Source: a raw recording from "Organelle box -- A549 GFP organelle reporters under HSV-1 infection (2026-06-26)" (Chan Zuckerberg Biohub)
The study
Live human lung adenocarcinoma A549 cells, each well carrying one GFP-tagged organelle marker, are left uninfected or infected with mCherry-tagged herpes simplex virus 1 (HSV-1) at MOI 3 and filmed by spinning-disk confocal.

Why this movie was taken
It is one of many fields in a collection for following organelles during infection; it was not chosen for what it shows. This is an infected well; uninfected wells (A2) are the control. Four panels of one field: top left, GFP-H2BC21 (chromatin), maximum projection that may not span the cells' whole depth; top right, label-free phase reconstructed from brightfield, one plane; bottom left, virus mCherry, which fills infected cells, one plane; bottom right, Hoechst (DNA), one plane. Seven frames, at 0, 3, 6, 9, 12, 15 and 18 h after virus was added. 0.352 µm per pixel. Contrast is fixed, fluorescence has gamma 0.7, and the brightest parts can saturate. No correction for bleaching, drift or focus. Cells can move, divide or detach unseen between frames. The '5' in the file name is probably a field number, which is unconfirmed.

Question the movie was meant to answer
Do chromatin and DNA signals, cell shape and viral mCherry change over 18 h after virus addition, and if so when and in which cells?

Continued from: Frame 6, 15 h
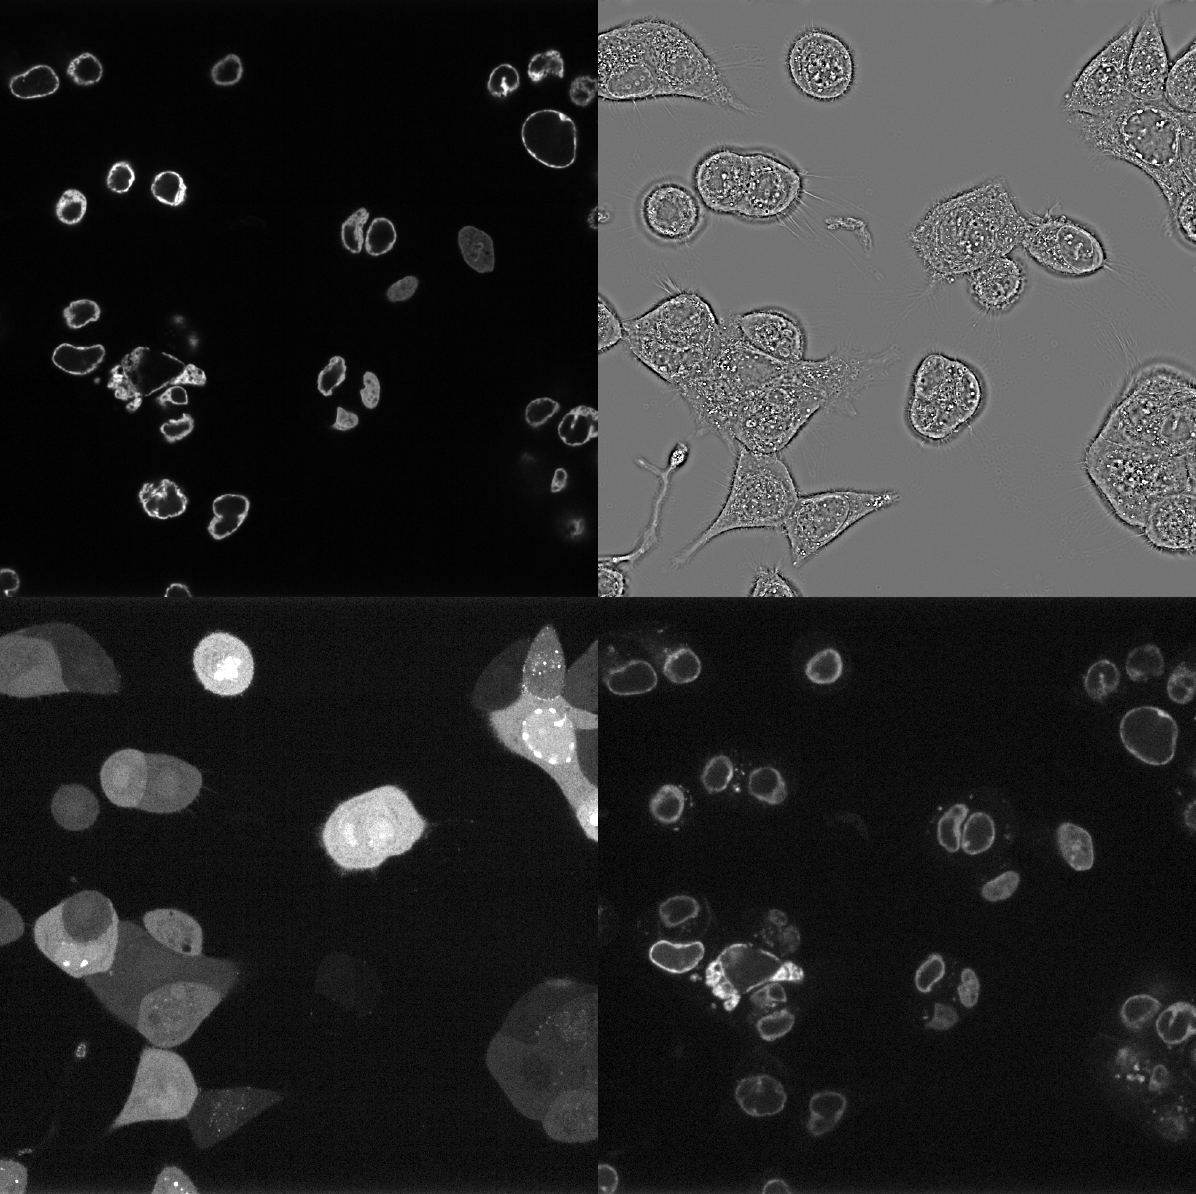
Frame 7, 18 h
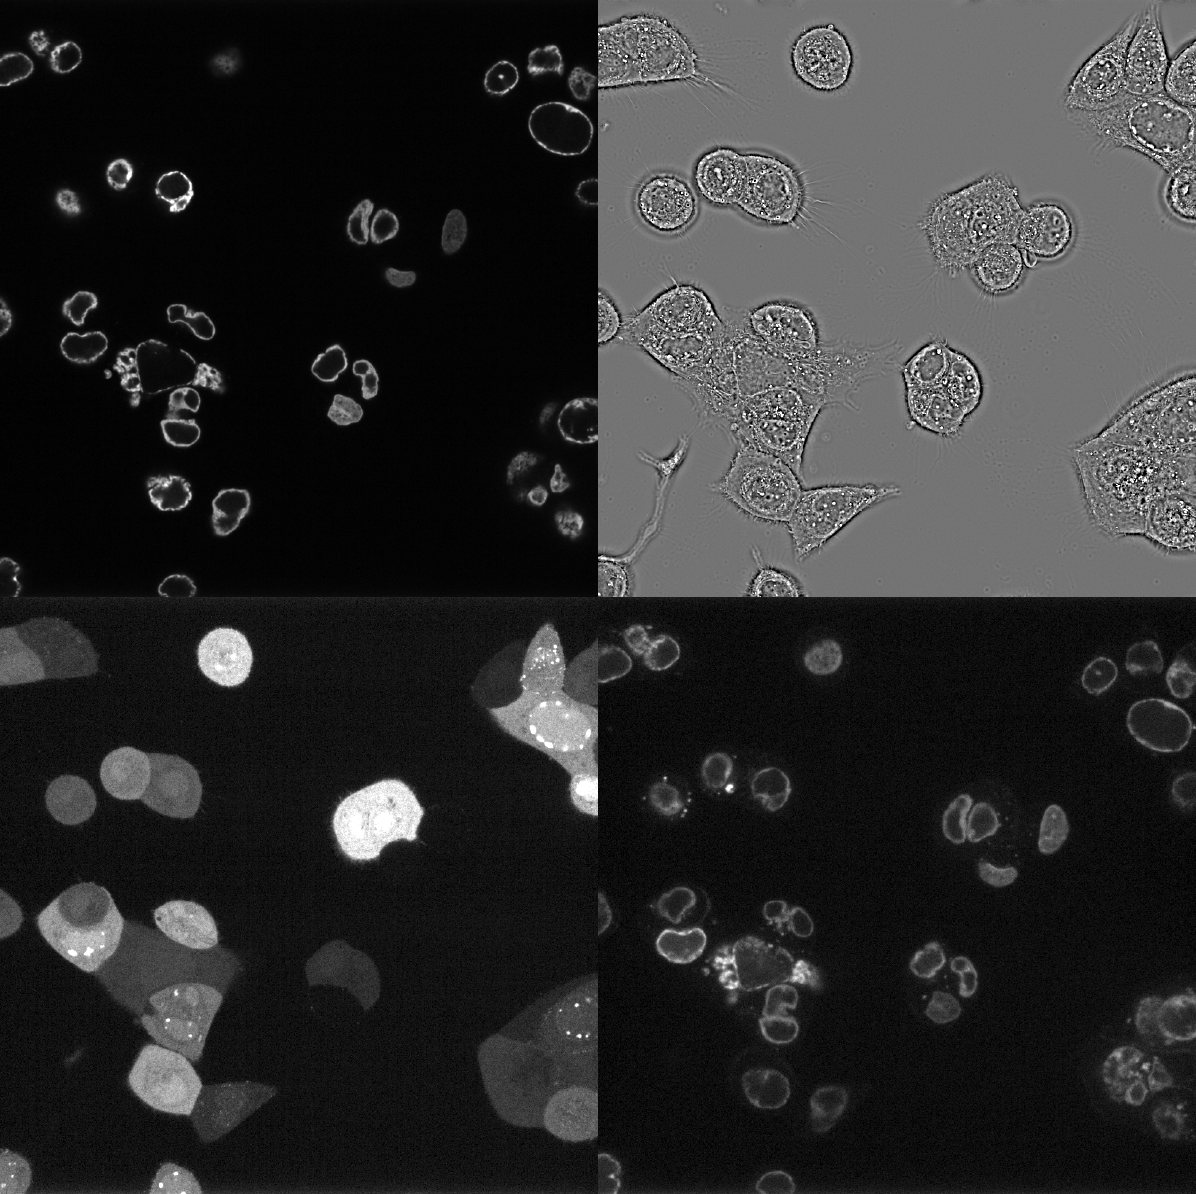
HSV-1 has now advanced in two of the three visible nuclei of the central cluster: one is a chromatin rim and the other, filled at 15 h, has opened two voids separated by a bridge, and mCherry has risen around both. The third nucleus is still filled, and its cell stays dark behind a sharp mCherry boundary, so remodelling tracks infection cell by cell even in close contact. The elongated cell has rounded against the binucleate cell, as the spindle cell did. Both keep filled nuclei beside this very bright neighbour and carry at most a trace of mCherry, clearest in the spindle cell, which could be onset or light scattered from the neighbour. Contact has not yet produced clear infection, and rounding again comes before any clear reporter.

In the right-hand island and the lower part of the left sheet, mCherry foci have sharpened around emptied nuclei, resembling the earlier upper-right cell. This is probably a recurring late stage of viral protein assembly. The triangular cell has pulled in its tail while brightening.

The isolated round cell's chromatin rim has blurred, probably because its nucleus left focus rather than recovered. Most infected cells remain attached, so 18 h of infection has remodelled nuclei without widespread visible lysis.

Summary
In other work, HSV-1 replication compartments grow from single genomes, merge (PMC6546242) and push host chromatin to the nuclear edge (PMC6832731). The changes in these A549 cells fit that sequence. At 0 h, H2B-GFP and Hoechst filled the nuclei and mCherry was at background. By 3 h one lower-left cell had rim-bound chromatin and weak mCherry, and the isolated round cell's Hoechst was already a ring without clear mCherry. Several nuclei had emptied or split into voids by 6 h, many by 9 h and most by 12 h. Bridges between voids later disappeared in some nuclei, as expected if compartments merged. mCherry kept rising after chromatin had reached the rim, and in some cells it formed foci around the nucleus. The central cluster lagged: mCherry appeared in two of its three visible cells at 15 h, and by 18 h one of those nuclei was a rim, the other had two voids and the third was still filled. Two cells touching the bright binucleate cell still had filled nuclei and at most a trace of mCherry. Many cells retracted or rounded, some respread, and most infected cells remained attached at 18 h.

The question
Largely answered. Chromatin and DNA redistribute together to the nuclear rim, first in one cell at 3 h, then asynchronously across most of the field by 12 h, with the central cluster following at 15–18 h. Three uninfected A2 fields show neither progressive hollowing nor cell-filling mCherry, so both belong to infection. Their order varies or is unresolved at 3 h intervals: the round cell's DNA cleared before clear mCherry (3 h), the partitioned upper-right nucleus already sat in a faintly positive cell (6 h), and one cluster cell was mCherry-positive while its nucleus was still filled (15 h). The small round holes at 3 h are equally common in A2 and do not mark infection. Cell shape follows neither signal cell by cell, because cells without clear mCherry also round. As a population, though, cells here fell from covering about three-quarters of the field to under half, while A2 cells gained area and divided; no mitotic figure is evident here. Retraction therefore goes with infection in these wells. Hoechst also dims in A2, so its overall loss is not evidence of viral damage.

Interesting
1. Two nuclei sharing one mCherry-positive body were out of step at 9 h, one emptied and one filled; both later hollowed. They probably lay in two separately outlined, mCherry-negative cells at 6 h, so one infected cell probably fused with a less advanced neighbour. Fusion was not widespread, as sharp mCherry steps persist elsewhere; in other work, efficient syncytium formation is typical of fusogenic variants (PMC10892784). Confidence is moderate, since the merger fell between frames. Test with a membrane marker, labelled viral genomes and faster imaging.

2. Several left-hand cells rounded by 9 h and respread by 12–15 h while infection advanced. A2 cells rounded mainly to divide, so this rounding is probably infection-linked but reversible contractility rather than terminal damage. I am fairly sure of the reversal, less of its cause. Test ROCK inhibition with adhesion and actin markers.

3. mCherry foci line the rim of the large upper-right nucleus by 12 h and persist to 18 h; similar foci appear in other cells by 18 h. They could be viral protein or capsid assemblies, or reporter aggregates: some fluorescent tags on the capsid protein VP26 form nuclear aggregates that often lack capsids (PMC3432071). The pattern is clear, its identity uncertain. Test by knowing which protein carries mCherry, staining capsid and lamin, and correlative electron microscopy.

